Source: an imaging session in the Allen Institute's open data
# Sixty-six somatostatin cells that follow the picture, and four that follow the mouse

For five minutes before its task began, this mouse ran in front of a grey screen and now and then stopped to lick a dry spout. Of 70 somatostatin (Sst) interneurons watched in its visual cortex, 66 were almost silent. The other four, all in the lateral visual area, were busy. Three fired when the mouse braked and licked, and the fourth fired while it ran. Then pictures began to flash. On average, a flash drove the quiet majority up and pushed the four busy cells down.

One genetic label therefore covered two opposite ways of working. The majority held surprises too. Their responses fell to a third when the mouse rested, but took about ten seconds to do so. While it ran, they were selective enough that a dozen cells could usually name the picture on the screen. And they rose earlier in the higher visual area than in the primary one.

## The circuit and the experiment

Other work has established the outline of the circuit. Most Sst cells in the upper cortical layers collect excitation from many nearby pyramidal neurons and return inhibition to pyramidal dendrites. This pooling makes them respond well to large stimuli (Adesnik et al., 2012, Nature). They inhibit, and are inhibited by, interneurons that express vasoactive intestinal peptide (VIP). The balance between the two classes helps to decide how strongly pyramidal dendrites respond to their input.

Here Sst cells carried the calcium indicator GCaMP6f in a four-month-old male mouse. They were imaged about 11 times a second, at three depths from 150 to 300 µm, in both the primary visual cortex (V1, 30 cells) and the neighbouring lateromedial area (LM, 40 cells). These counts leave out four probable second views of the same cell and one probable dendrite. Activity is given as a percentage of each cell's baseline fluorescence, with the glow of surrounding fibres subtracted.

For an hour, one of eight natural pictures flashed for 250 ms every 750 ms, and the mouse earned water by licking when the picture changed. It knew the pictures from 25 earlier sessions. This was, however, the first session in which flashes were occasionally left out, 162 times in all. A second grey period and ten showings of a 30-second film followed.

The mouse was impulsive. It started a bout of licking about every 3.5 seconds and spoiled 811 of 957 trials by licking early. It caught 55 of 122 changes and licked at 4 of 19 sham changes. It ran for most of the first 40 minutes and rested more and more after that, though it still licked during rests.

## Four cells in LM are turned down by pictures

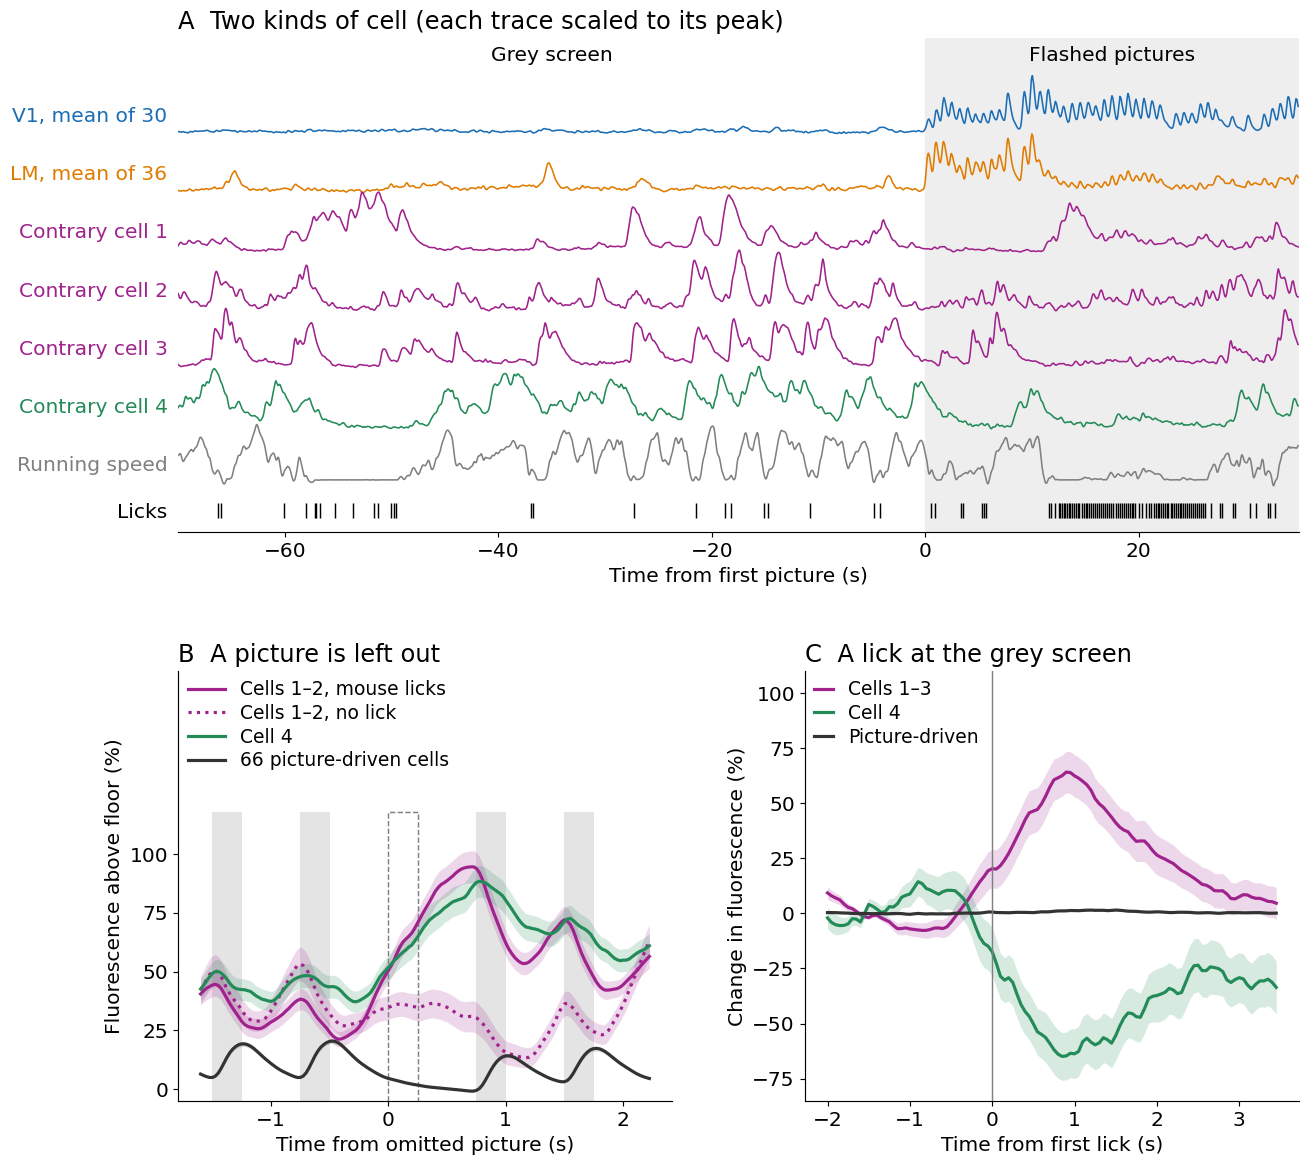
Flashes excited 66 cells and, on average, suppressed four. Three of these contrary cells lay at 300 µm and one at 235 µm. On the opening grey screen they produced 39 to 81 detectable calcium events a minute. The median picture-driven cell produced one every two minutes, and the busiest of them 12 a minute.

A flash lowered the four cells' signals by 14 to 60% compared with the same moment of an omitted flash. The weakest average belonged to cell 3, which was excited by one picture and suppressed by the other seven. Between flashes the cells climbed back. When a flash was left out, cells 1, 2 and 4 went on climbing, by an average of 20 to 39% of baseline, until the next picture cut them off. None of the 66 picture-driven cells rose significantly during an omission.

The climb looks like a signal of violated expectation, but in cells 1 and 2 it depended on licking (panel B). They rose by 61 and 33% in the 98 omissions with a lick within a second, and hardly at all in the other 64. Only cell 4 climbed either way. The climb also begins in ordinary gaps, and the same cells are active on a grey screen where no picture is due. An omission may simply uncover activity that the picture would have cut short.

If the suppression is inhibition, its obvious source is the Sst majority next door, yet it did not follow their strength. The majority in LM responded seven times more strongly to their best picture than to their worst. Those two pictures suppressed three of the contrary cells almost equally: by 48 and 47% in one cell, 59 and 63% in another, and 40 and 35% in the third. However, a flash briefly removed more than 80% of these cells' detectable events, so even weak inhibition may leave little to suppress. The source remains open.

## The same four cells track the animal's own actions

On the grey screen, with no picture and no water, the start of a lick bout was followed by a rise of 41 to 70% of baseline in the three cells at 300 µm. It peaked after about one second (panel C, nearly 60 bouts). The picture-driven cells moved by 1% on average. The three cells lay 230 to 390 µm apart, yet their activity was correlated at 0.41 to 0.67. The fourth cell followed running speed (correlation 0.37) and dropped by 61% of baseline when the mouse stopped to lick, although it too rose when a lick came from standstill.

Braking is not required, because the three cells rose by 41 to 74% after 64 unrewarded bouts during the task in which the mouse was already standing still. Nor do they count licks. The long bouts of drinking after a reward strongly recruited only one of them. They seem to mark a brief change of posture or arousal that goes with an attempt to lick. Movement of the brain is an unlikely cause, since the 16 picture-driven cells in the same imaging plane rose by about 10% at most.

Their identity is unknown. Suppression by familiar pictures and a climb during omissions are the published signature of VIP cells in this task (Garrett et al., 2020, eLife). Sst subtypes are known to differ in how they follow behavioural state (Bugeon et al., 2022, Nature), and this mouse line also labels a few percent of fast-spiking cells (Hu et al., 2013, Frontiers in Neural Circuits). My guess is a minority that receives a strong movement or neuromodulatory input, gated by vision. The right scene can also bring them on: cell 2 peaked at the same point in all ten showings of the film, running or resting, while the LM majority were nearly silent. Four of 40 cells in LM against none of 30 in V1 is too few to show that such cells favour LM.

## The majority need vision, and rest slowly turns them down

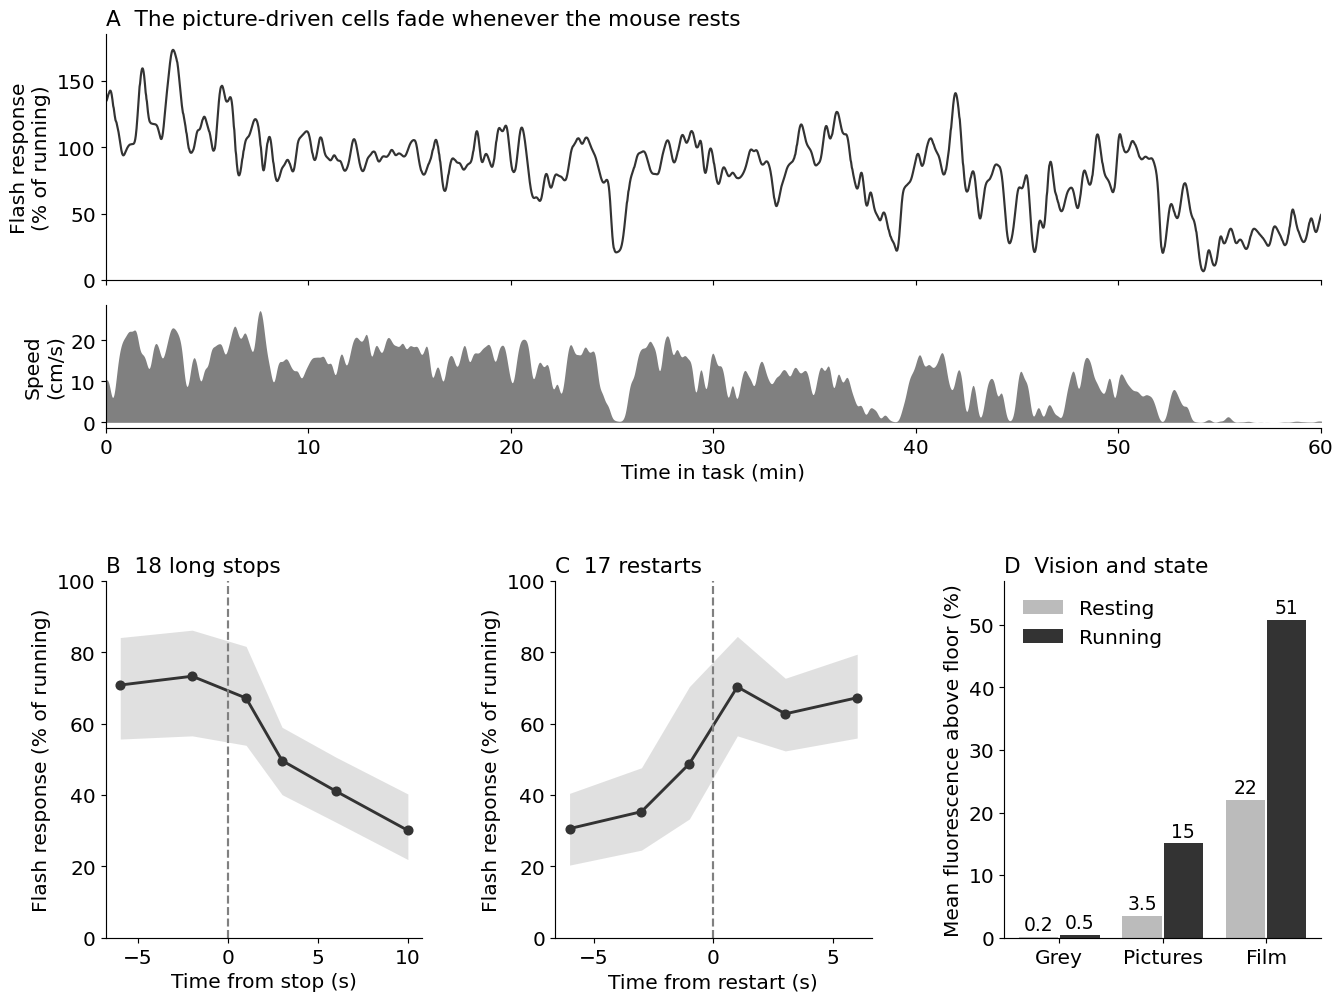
Running alone did almost nothing to the picture-driven cells. On the grey screen they sat 0.5% above their resting floor while the mouse ran. Flashed pictures raised their mean activity to 3.5% during rest and 15% during running. The film raised it to 22% and 51% (panel D). Part of the film's advantage is that it never goes blank, but the level reached in a cell's most active 1% of moments was also higher in 60 of the 66 cells, by a median factor of 2.7. The task pictures typically used only the lower part of these cells' range.

Behavioural state thus multiplied the visual response. Once the mouse had gone ten seconds without running, a flash evoked 31% of the response that the same picture evoked during running (95% interval 27 to 35%). All 66 cells fell, and 59 fell by more than half.

The wheel itself was not the main control. During pauses of under three seconds, with the wheel essentially stopped, responses remained at 78%. In 18 long stops the fade could be followed directly (panel B). Responses stood at 73% of the usual running level just before the stop, 67% in the first two seconds, 50% at two to four seconds and 30% at eight to twelve seconds. Recovery began before the running did. Across 17 restarts, responses rose from 31% during rest to 49% in the last two seconds before the mouse set off, and to 70% in the first two seconds after (panel C).

Rests came late in the session, and running responses did decline over the hour, from 121% of their average to 84%, as the mouse slowed. But drift cannot explain the fade. Over the half hour in which running and rest alternated, responses were 93% in one state and 32% in the other. In the film, the same scenes evoked 40% as much activity at rest as during running. The effect was smaller, though still clear, when running and rest fell within one unbroken series of the same picture: rest then gave 55%.

It is known that running increases Sst activity during visual stimulation but not in darkness (Pakan et al., 2016, eLife; Dipoppa et al., 2018, Neuron). The second study also found an increase on a grey screen, which was barely present here. This session adds the time course, a rise that anticipates running and a fall that lags it by seconds. That suggests arousal acting on the cells or on the pyramidal neurons that feed them. Acetylcholine is a candidate, because cholinergic axons in cortex show sustained activity during locomotion (Reimer et al., 2016, Nature Communications). The pupil was tracked too poorly to test this, and the eye was about a tenth narrower during rest, which could also contribute.

## Each picture recruits its own pattern and amount of Sst activity

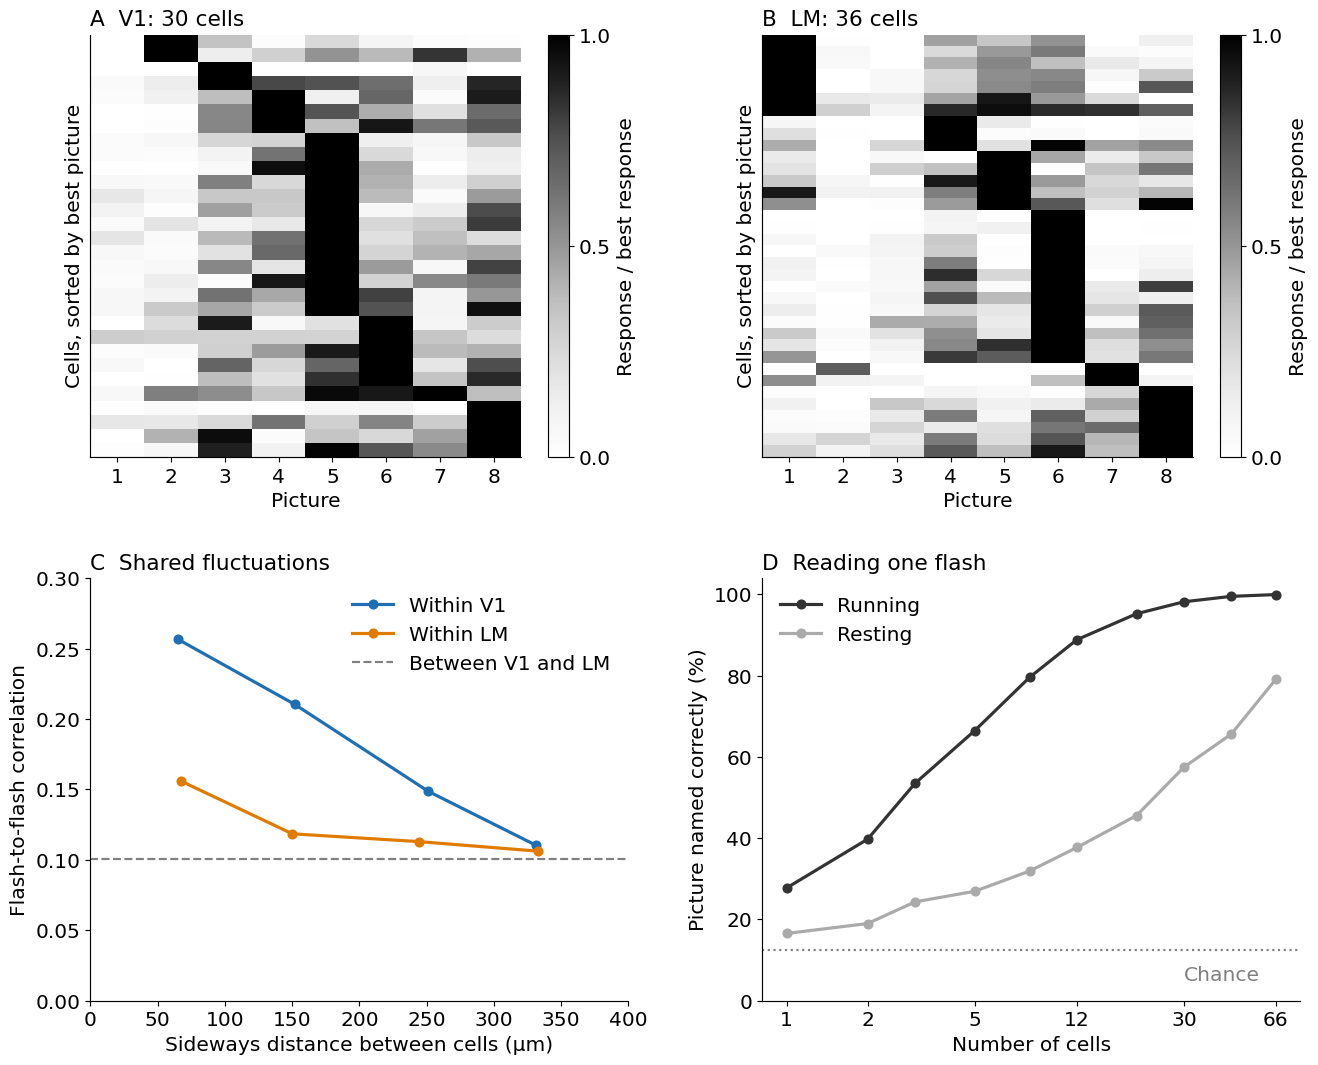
Cells that pool many inputs might be expected to respond to every picture alike. All 66 distinguished among the pictures. The median cell gave more than half of its best response to just two of the eight, and 15 cells did so for only one. The cells were also dependable. During running, the median cell responded to 94% of the flashes of its best picture, counting as a response anything above the level reached in 95% of omissions. By that standard about half of the population responded to a typical flash during running, and about a fifth during rest.

Preferences did not average out across a patch of cortex. The summed response in V1 varied 18-fold from picture to picture, although the pictures were matched in mean brightness. Thirteen of the 30 V1 cells preferred the same picture, and 13 of the 36 LM cells agreed on a different one. Picture 1 barely touched V1 but was the favourite of seven LM cells. Picture 3 drove V1 well and was the weakest in LM. Its arrival can be seen in the first figure, about ten seconds into the task, where LM falls away and V1 carries on.

A few cells were therefore enough to identify a single flash during running (panel D). On stretches of the session that it had not been trained on, a linear readout named the picture 28% of the time from one randomly chosen cell, against 12.5% by chance. It reached 67% with five cells, 89% with twelve and 98% with thirty. Rest weakened this code without replacing it. The readout learned during running was still 79% correct at rest with all 66 cells, about what eight cells achieved during running. The full population needed no repetition, and named all 61 new pictures that arrived during running on their first flash. Twelve cells managed about 74% of these.

The likely mechanism is that neighbouring Sst cells draw on overlapping pools of pyramidal neurons, which look at one part of the screen. A picture with strong structure in that part would recruit most of them. The disagreement between V1 and LM could then simply mean that the two patches looked at different places. Receptive fields were not mapped, so it is not evidence that the areas prefer different features.

## Neighbours in V1 fluctuate together across depths

Responses to the same picture varied from flash to flash, and some of this variation was shared even after allowing for running, brain movement and slow drift. In V1 the correlation was 0.26 for cells less than 100 µm apart sideways. It fell steadily to 0.11 beyond 300 µm, about the same as the 0.10 between a V1 cell and an LM cell (panel C). Depth hardly mattered. Pairs in the same plane averaged 0.20, and pairs 75 or 150 µm above one another averaged 0.18.

LM showed less local structure. Its correlations ran from 0.16 to 0.11 over the same distances, a slope hard to tell from chance. Stray light from surrounding fibres may inflate all these values. Doubling the correction for it lowered them, but left the V1 gradient in place, from 0.17 to 0.07.

V1's Sst cells thus seem to share a local drive that extends vertically through the upper layers and fades over about 300 µm sideways, most of the width imaged, on top of a weaker signal common to both areas. Overlapping pyramidal input would produce this pattern. So might small eye movements, which change the image in similar ways for neighbouring cells.

## Sst cells in LM rise before those in V1

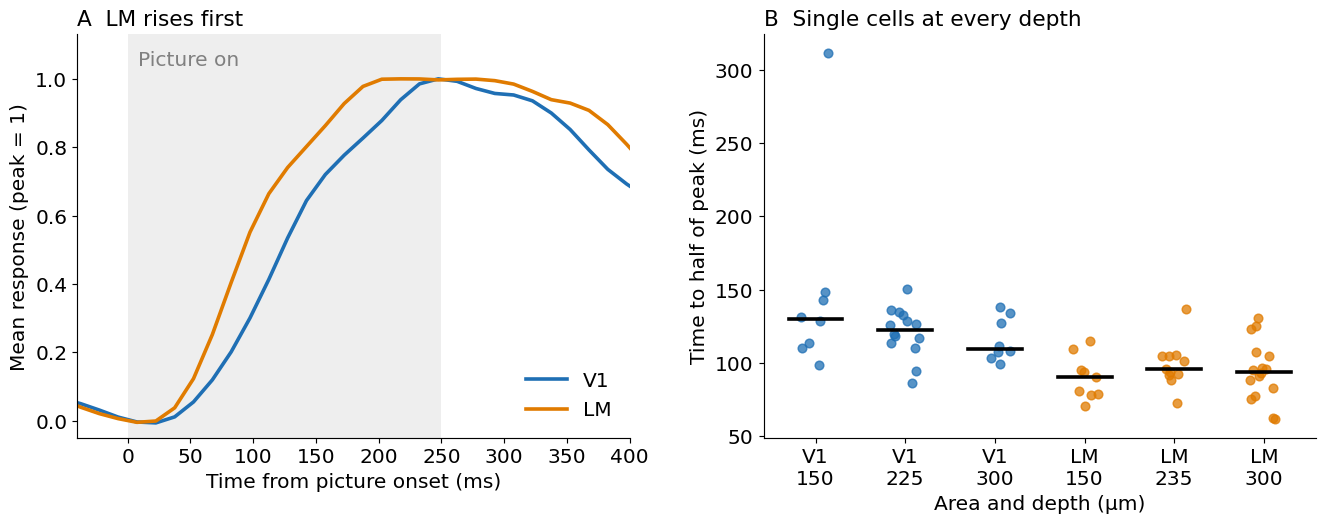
LM receives much of its visual input from V1, so its cells might be expected to respond later. Here they responded earlier. The median LM cell reached half of its peak 93 ms after picture onset, and the median V1 cell after 123 ms. All three LM depths (90 to 96 ms) were ahead of all three V1 depths (110 to 130 ms). LM led for each of the eight pictures, by 12 to 45 ms, and it led during rest as well as running. The mesh of Sst fibres around the cell bodies showed a similar lead of 25 ms.

The gap is shorter than one imaging frame, and can be measured only because thousands of flashes fell at different moments within the frame. A clock error between planes could mimic it. However, jolts of the brain reach all planes at once, and they confirmed the planes' relative timing to within about 12 ms. Differences in response size did not explain the lead either.

This does not show that visual signals reach LM first. The lead was only 17 ms at one fifth of the peak, so part of it reflects a steeper rise, and calcium reports accumulated spikes. Excitatory synapses onto Sst cells are known to strengthen during a burst, which makes the cells' recruitment depend on how hard their inputs fire. My guess is that the LM cells receive a sharper opening volley, while the V1 cells build up through the flash. With one patch per area, the difference could also belong to these two patches alone.

## The majority take little notice of the task

The event that earned water meant little to the picture-driven cells. Allowing for which picture was shown and for the animal's state, the response to a changed picture was 97% of the response to the repeat just before it (interval 87 to 107%). The surrounding mesh of fibres did respond 22% more to a change (interval 10 to 37%), so dendrites or other Sst cells may carry a signal that these cell bodies lack. Outside rests, 45 caught and 42 missed changes evoked indistinguishable responses in the cells, at 93 and 88% of the expected size. The mouse did catch fewer changes at rest, 29% against 52% otherwise, but lower arousal could account for both the weak responses and the misses.

Repetition wore the cells down only slightly. After 30 or more flashes of one picture, responses were about 8% smaller in V1 and 15% smaller in LM than on the first few repeats. During an omission the cells simply sank to their grey-screen floor. The returning picture evoked no rebound. Its response was unchanged or up to about a quarter smaller, depending on how the lingering calcium from earlier flashes is counted. The mouse did notice the gap, and began licking at 32% of returning flashes against 19% of ordinary repeats.

These cells behave as though they report present visual drive, scaled by state, with little memory of the previous flash. Facilitating synapses may offset the adaptation of their pyramidal inputs, though that is a guess, since no pyramidal cells were recorded.

In this one mouse, then, Sst activity came in two forms that alternated in time. A large, picture-specific population was active while something was on the screen and the animal was alert. A small population filled the gaps and followed what the animal was doing. Whether the two inhibit the same targets remains unknown.

